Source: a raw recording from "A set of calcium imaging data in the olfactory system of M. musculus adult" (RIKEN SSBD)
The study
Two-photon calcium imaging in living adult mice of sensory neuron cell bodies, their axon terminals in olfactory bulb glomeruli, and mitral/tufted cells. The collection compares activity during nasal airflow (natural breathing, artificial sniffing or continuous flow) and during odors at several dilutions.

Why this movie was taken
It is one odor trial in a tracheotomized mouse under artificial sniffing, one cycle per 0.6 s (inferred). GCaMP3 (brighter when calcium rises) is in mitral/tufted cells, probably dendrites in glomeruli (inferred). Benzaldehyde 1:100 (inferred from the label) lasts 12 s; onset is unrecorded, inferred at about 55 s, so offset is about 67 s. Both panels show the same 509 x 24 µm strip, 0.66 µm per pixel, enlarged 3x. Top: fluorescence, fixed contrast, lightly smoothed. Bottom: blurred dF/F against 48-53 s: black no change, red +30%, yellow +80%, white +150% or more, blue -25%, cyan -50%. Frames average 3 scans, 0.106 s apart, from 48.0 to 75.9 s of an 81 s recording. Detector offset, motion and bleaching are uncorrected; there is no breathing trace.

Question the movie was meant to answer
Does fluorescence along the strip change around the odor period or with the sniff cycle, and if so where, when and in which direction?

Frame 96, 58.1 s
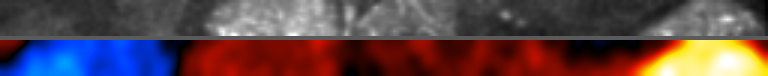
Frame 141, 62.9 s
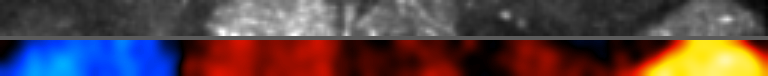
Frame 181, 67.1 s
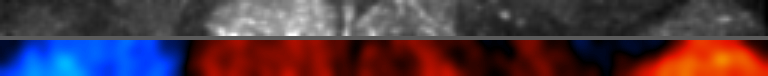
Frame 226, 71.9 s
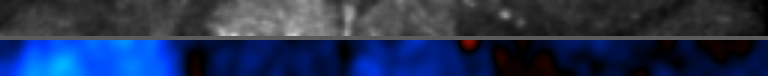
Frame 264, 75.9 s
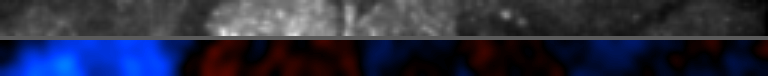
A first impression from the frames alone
Odor excites, then silences, and removes resting fluorescence that seems to be ongoing activity. Seen: the left end joins the onset burst, crosses below baseline within about half a second, loses its sniff pulse and stays down to the last frame. The loss is structured: a patch over the bright resting spot falls furthest, with a second deep patch nearer the leader, and the spot nearly vanishes from the fluorescence panel. It outlasts far-end excitation by more than 6 s, and a faint pulse returns at the end. Inference: part of the resting image is airflow-driven calcium, and strong odor input then blocks or adapts that input. Uneven depth could mean dendrites or cells within one glomerulus differ in tonic drive. Adaptation and suppression are known; the abrupt sign flip with near-complete loss of airflow response is what deserves a look.

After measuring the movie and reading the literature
Strong odor switches off a glomerulus's sniff-driven glow
In four of four trials on one patch of one mouse's olfactory bulb, a strong odor caused a single burst, after which the patch almost stopped pulsing with each puff of air and lost roughly 40 to 55% of its resting glow, most where its air-driven pulses had been largest.

What cannot be tested here comes first: there is no airflow pause, no axon-terminal recording, no lower dilution and no z-stack, and everything concerns one glomerulus in four trials.

Before odor, the left glomerulus pulses with each artificial sniff by 18% of its baseline. Benzaldehyde evokes one burst (1.5-1.8 times baseline). Fluorescence crosses below baseline 0.53-0.85 s after onset, and the pulse falls to about 1%. It stays 47-56% below baseline just after odor, and a 3% pulse returns at the end. This holds in 4 of 4 trials and 600 of 600 pixels, with baseline restored between trials. Its brightest later frame stays under the pre-odor trough. Neighbours keep their image (r at least 0.97), arguing against drift or general defocus. The observation is confirmed.

Could processing make it? The frames average three scans, which trims the pulse by only about 5% (inference), and the excerpt shows the first 9 s after odor, so full recovery is seen only through the next trials' baselines. Gamma and the unknown detector offset move the loss between 40 and 55%, but not its sign, map or ratio to the pulse.

Is the lost light ongoing activity? Loss correlates with pulse amplitude at 0.96-0.98, but brightness alone gives 0.91-0.95. After removing brightness the link remains (partial r 0.61-0.86, 4/4; nulls at most 0.28). Loss is 2.6-2.9 times the pulse, within the 2.3-3.7 expected if brief sniff inputs pile up in a slow indicator (assumed parameters). The loss may therefore be the standing sum of sniff responses. Against this, glomerulus 2 pulses almost as strongly yet loses under 20%, with weak pixel partials, and burst size does not predict loss. Glomerulus 3 behaves as an intermediate case.

The patches do not require dendrites with different tonic drive: the loss/pulse ratio is nearly constant, though this depends somewhat on the background assumed.

What stops the activity is untested. Sensory adaptation or depolarization silencing is slightly favoured; silencing after a burst is documented in sensory neurons lacking OMP. Inhibition in the bulb is nearly as likely.

The nearest paper opened, PMC8059884, reports biphasic glutamate responses in 26 of 748 pairs and links suppressed calcium to reduced glutamate. Airflow-driven basal calcium is also known. Left as new is the match between an odor's lasting loss and the clean-air pulse map. The probable source paper and Lecoq 2009 could not be read. This is a clear new case of a known kind.

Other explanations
1) Inhibition of mitral/tufted dendrites with intact input: same sign and flip expected; persists 8 s after odor while neighbours pulse again, which is awkward but not excluding. About 35% as main cause; presynaptic inhibition about 10% more.
2) Odor inhibiting basal receptor activity directly: an excitatory burst comes first in 4/4; about 5%.
3) Focus or lateral shift: no lateral shift, neighbours at least 0.97, recovers by next trial. No z-stack, so a purely local axial change is not formally excluded; under 3%.
4) Bleaching: baseline restored each trial; under 1%.
5) Blood absorption or stray light as main cause: cannot remove the pulse in one glomerulus only; under 3%.
6) Display decoding: alters the percentage (40-55%) but not sign, flip, pulse loss or partials.
7) Dendrites differing in tonic drive (first reader): not required. Loss/pulse is near constant, and a 0.05 background removes dependence of fractional loss on F0 (r 0.02-0.14; CV 0.11-0.13); but a 0.08 background overcorrects (r -0.25 to -0.35), so the true background matters. About 15-20% that drive differences add something.

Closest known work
PMC8059884 (Moran 2021; opened): nearest paper opened. Glutamate and calcium imaging on mitral/tufted tufts; biphasic excitatory-suppressive glutamate responses in 26/748 (3.5%) and pure suppression in 54/748 (7.2%) of glomerulus-odor pairs; higher concentration turns sniff responses into strongly adapting ones; suppressed calcium often with glutamate below baseline, for which adaptation is one suggested cause. Same: sign, layer, candidate cause. LEFT AS NEW (passages read): the size of the resting loss and its match to the clean-air pulse map, in one glomerulus.
PMC13116878 (2026; opened): basal glomerular calcium is stable and partly airflow-driven (nostril plug and TTX lower it). Differs: awake, mixed cell types, not removed by odor.
PMC11908152 (preprint; opened): excitation and suppression rise together with concentration, explained by inhibition.
PMC7198493 (opened): sensory neurons lacking OMP burst then fall silent under odor or mechanical puffs; mechanism only, heterozygous controls keep firing.
PMC8474650, PMC4585128 (opened): adaptation of odor response amplitude, one favouring the bulb, the other the periphery.
PMC7335155 (opened): mixture antagonism in sensory neurons.
PMC3610170 (opened): resting fluorescence higher awake, linked to spontaneous activity.
PMC6666444 (Lecoq 2009, id recalled from a reference list): not available; possibly nearer than all of these.

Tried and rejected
Image shift search (none; an earlier script crashed). Bleaching (none). Off-frequency lock-in. Pre-odor null loss map and off-frequency amplitude map (at most 0.28). Alternative gamma and black level (percent changes, conclusion does not). Onset-burst map as predictor of loss (failed). Far-end decay as an independent indicator time constant (fit unstable). Same pixel test in glomerulus 2 (weak) and 3 (holds). The raw correlation of 0.96-0.98 was demoted because brightness alone gives 0.91-0.95. 'Different tonic drive' not required. Residual ripple in the left glomerulus during odor has a shifted phase, so it was not counted as surviving response. All ten searches used without finding the source paper.

